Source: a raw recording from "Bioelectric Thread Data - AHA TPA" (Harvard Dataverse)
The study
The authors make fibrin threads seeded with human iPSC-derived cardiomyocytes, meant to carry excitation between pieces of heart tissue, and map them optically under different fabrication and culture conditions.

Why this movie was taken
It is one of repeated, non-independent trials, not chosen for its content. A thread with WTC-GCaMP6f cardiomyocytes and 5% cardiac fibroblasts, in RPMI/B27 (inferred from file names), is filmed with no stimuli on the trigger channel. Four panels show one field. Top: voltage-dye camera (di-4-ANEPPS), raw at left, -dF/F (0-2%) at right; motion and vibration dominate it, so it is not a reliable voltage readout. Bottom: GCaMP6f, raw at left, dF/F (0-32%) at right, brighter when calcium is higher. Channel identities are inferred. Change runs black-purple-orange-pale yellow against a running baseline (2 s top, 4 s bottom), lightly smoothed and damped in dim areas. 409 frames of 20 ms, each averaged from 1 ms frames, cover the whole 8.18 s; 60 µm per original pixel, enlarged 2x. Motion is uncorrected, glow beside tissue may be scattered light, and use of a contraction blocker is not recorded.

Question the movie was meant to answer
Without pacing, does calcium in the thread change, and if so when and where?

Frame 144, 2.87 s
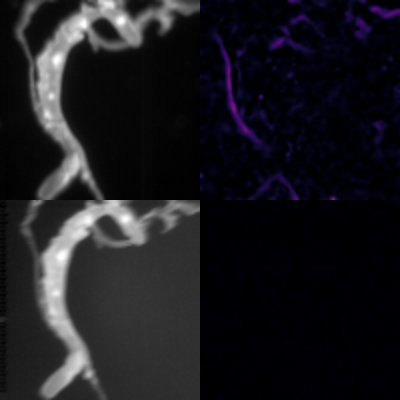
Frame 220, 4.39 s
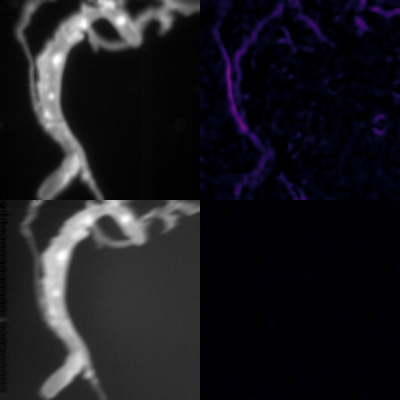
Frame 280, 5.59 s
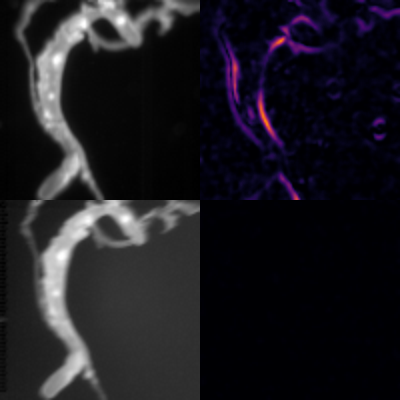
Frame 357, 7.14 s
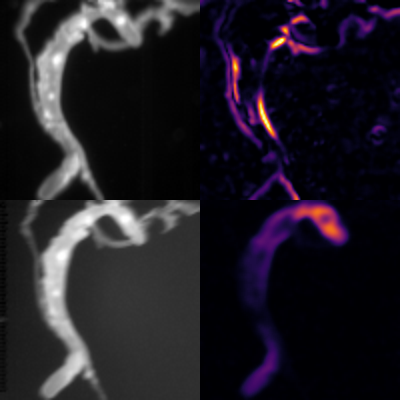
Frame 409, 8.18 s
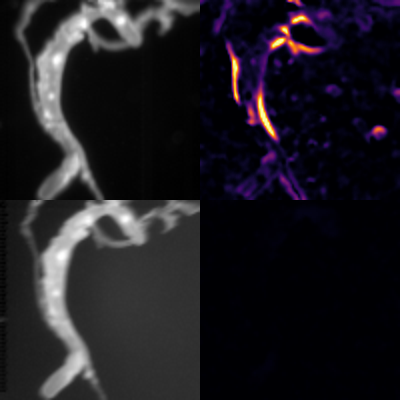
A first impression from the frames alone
The spontaneous beat starts at the most weakly responding site and spreads both ways. The first GCaMP6f rise at about 6.07 s is a small patch in the lower cable. By 6.30 s calcium is up in the fork and most of the cable. At 6.54 and 6.78 s the same site is a dim gap between two much brighter domains. A focus with few responsive or partly uncoupled cells could escape the electrical load of its neighbours and so pace them (established source-sink reasoning; its application here is inference). The same gap could also act as a weak bridge between the fork and the cable.

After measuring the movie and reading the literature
Beat start moves onto a weak link
In one lab-grown thread of human heart cells, a weakly responding spot that held up the first recorded spontaneous beat by roughly a third of a second responded more strongly in each later recording, and in the last two of four it was where the beat began.

In this one thread, two of four spontaneous beats begin inside a weakly responding segment; the other two begin above it. Why cannot be tested with these data: there are no clock times, coupling measurements or stains.

In the main movie the thread is silent for six seconds, then fires once. Calcium rises first in a small patch low in the cable, about 100 ms ahead of its neighbours by a 5 SD criterion, and excitation leaves it both ways at similar speeds. The site holds without smoothing and at four thresholds, and the second camera barely changes there, so averaging, scatter or motion is unlikely to have made it. The segment responds about half as much as its flanks. The first reader's wording needs trimming: other spots respond as weakly, at least one of them clipped by the display, and the raw cable is not narrower there.

The sister recordings add a sequence. Trial 000 starts about 15 pixels above the gap; the wave sweeps the upper cable, stalls, and the lower cable fires 388 ms later from the gap's edge outward. Trial 001 starts just above it, with a 136 ms step. Trials 002 and 003 start in it. The second camera, averaged over each flank, shows the lower cable lagging by 0.44, 0.14, 0.10 and 0.02 s; it may be reporting movement, but it agrees on timing. In two paced movies waves cross from above with 78-100 ms, and the 2:1 response at 2 Hz involves the whole thread.

Gap amplitude relative to its flank rises 0.27, 0.52, 0.53, 0.56, but this is softer evidence than it looks. Nearby flanks rise too, and about a third of the first step can come from scattered light adding out of step in 000. The 000 gap trace can be reproduced as scatter from its flanks, so whether the gap fired then is unknown.

A weak bridge in 000 is well supported, though an independent lower focus is not excluded. Reduced load on a partly uncoupled segment could let it lead, but in the trial where it was weakest it followed. Recovery from injury, gaining excitability while still partly isolated, fits better and remains inference. Locally faster cells, or ordinary wandering of the initiation site as in rat monolayers, are live alternatives with four beats. Time order is assumed from file numbers.

The record is silent and no paper was found. The nearest work opened models recovering ischaemic boundaries, where the least coupled layers emit beats. Only the sequence in one human thread was not found in my limited search. More timed unpaced beats, pacing on each side and staining would decide.

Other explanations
1. Locally faster automatic cells (nodal-like or calcium-overloaded), low dF/F meaning fewer responders. For: local first rise in 002 and 003. Against: two of four beats start elsewhere unless the local rate rose; the foot is no longer than at other foci by much (60, 40, 80, 60 ms). About 30%.

2. Ordinary wandering among competing sites, unrelated to the gap. For: four beats only, and site shifts are common in culture. Against: site and gap delay change in order, but an ordered run of four is weak evidence. About 30%.

3. In 000 the lower cable fired from its own focus, not by delayed conduction. For: a 0.35 s pause is long. Against: activation starts at the gap edge and coincidence within 0.4 s is unlikely with intervals above 5 s (inference). A slow foot (1.0% at s36, 1.6% at s40) precedes it, but scatter could give that. About 20%.

4. Optical artefact. First onset cannot be scatter from tissue not yet fired, and the earliest site survives no smoothing and four thresholds. But the 000 gap trace is 98-99% a mixture of its flanks, so whether the gap fired in 000 is unknown. About 5% for the focus; about a third of the 000-to-001 amplitude step may be optical.

5. Stretch, temperature or dye effects: not testable. (1, 2 and the main mechanism compete for the focus; 3 and 4 are separate questions.)

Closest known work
Nearest: PMC3174161 (passages read): modelling of an ischaemic boundary, citing the authors' experiments in rat monolayers. Ectopic sources arise in the least coupled layers and spread outward as the boundary moves during recovery. Differs in being an imposed injury with re-entry and spirals, not human or a thread. Left as new: only the sequence in one human thread.

PMC13351706 (passages read): modelling; poorly coupled regions isolate small clusters and become wave origins. Same principle; triggered beats, no recovery sequence.

PMC6130777 (passages read): optogenetic monolayers; ectopic waves leave a depolarised area where stimulating current is minimal. Imposed depolarisation, sites set by boundary curvature.

PMC4452796 (passages read): rat monolayers with 1.3-2.8 initiation sites per dish that change during recording, with a tendency to lower Cx43 on soft substrate. Same: site shifts. No mapped weak bridge.

PMC6610482 (passages read): hiPSC narrow isthmus with block at fast pacing; the spontaneous beat came from outside the field.

PMC10528042 (passages read): beating fibrin fibres with iPSC cardiomyocytes; the passages read give beating frequency, no initiation map.

PMC6864514 (search abstract only): engineered pacemaker source-sink mismatch.

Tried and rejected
- 'The gap is the single weakest site': rejected as stated.
- 'Anatomical narrowing': rejected from raw widths.
- 'A slow foot marks this focus': dropped; foci in 000 and 001 have similar ones.
- 'Gap amplitude trend is purely biological': not held; about a third of the 000-to-001 step at s46 can come from scatter timing, and near flanks rise too.
- 'The gap blocks paced waves': not seen. At 1.5 Hz the thread follows at about 1.5 Hz; at 2 Hz the whole thread beats at 1 Hz including above the gap, so that block is elsewhere.
- Separating the gap's own signal in 000 from flank scatter: failed; R2 0.98-0.99.
- Voltage camera in the gap itself: edge motion dominates. The flank dips could also be motion, so they count as timing of activity, not voltage.

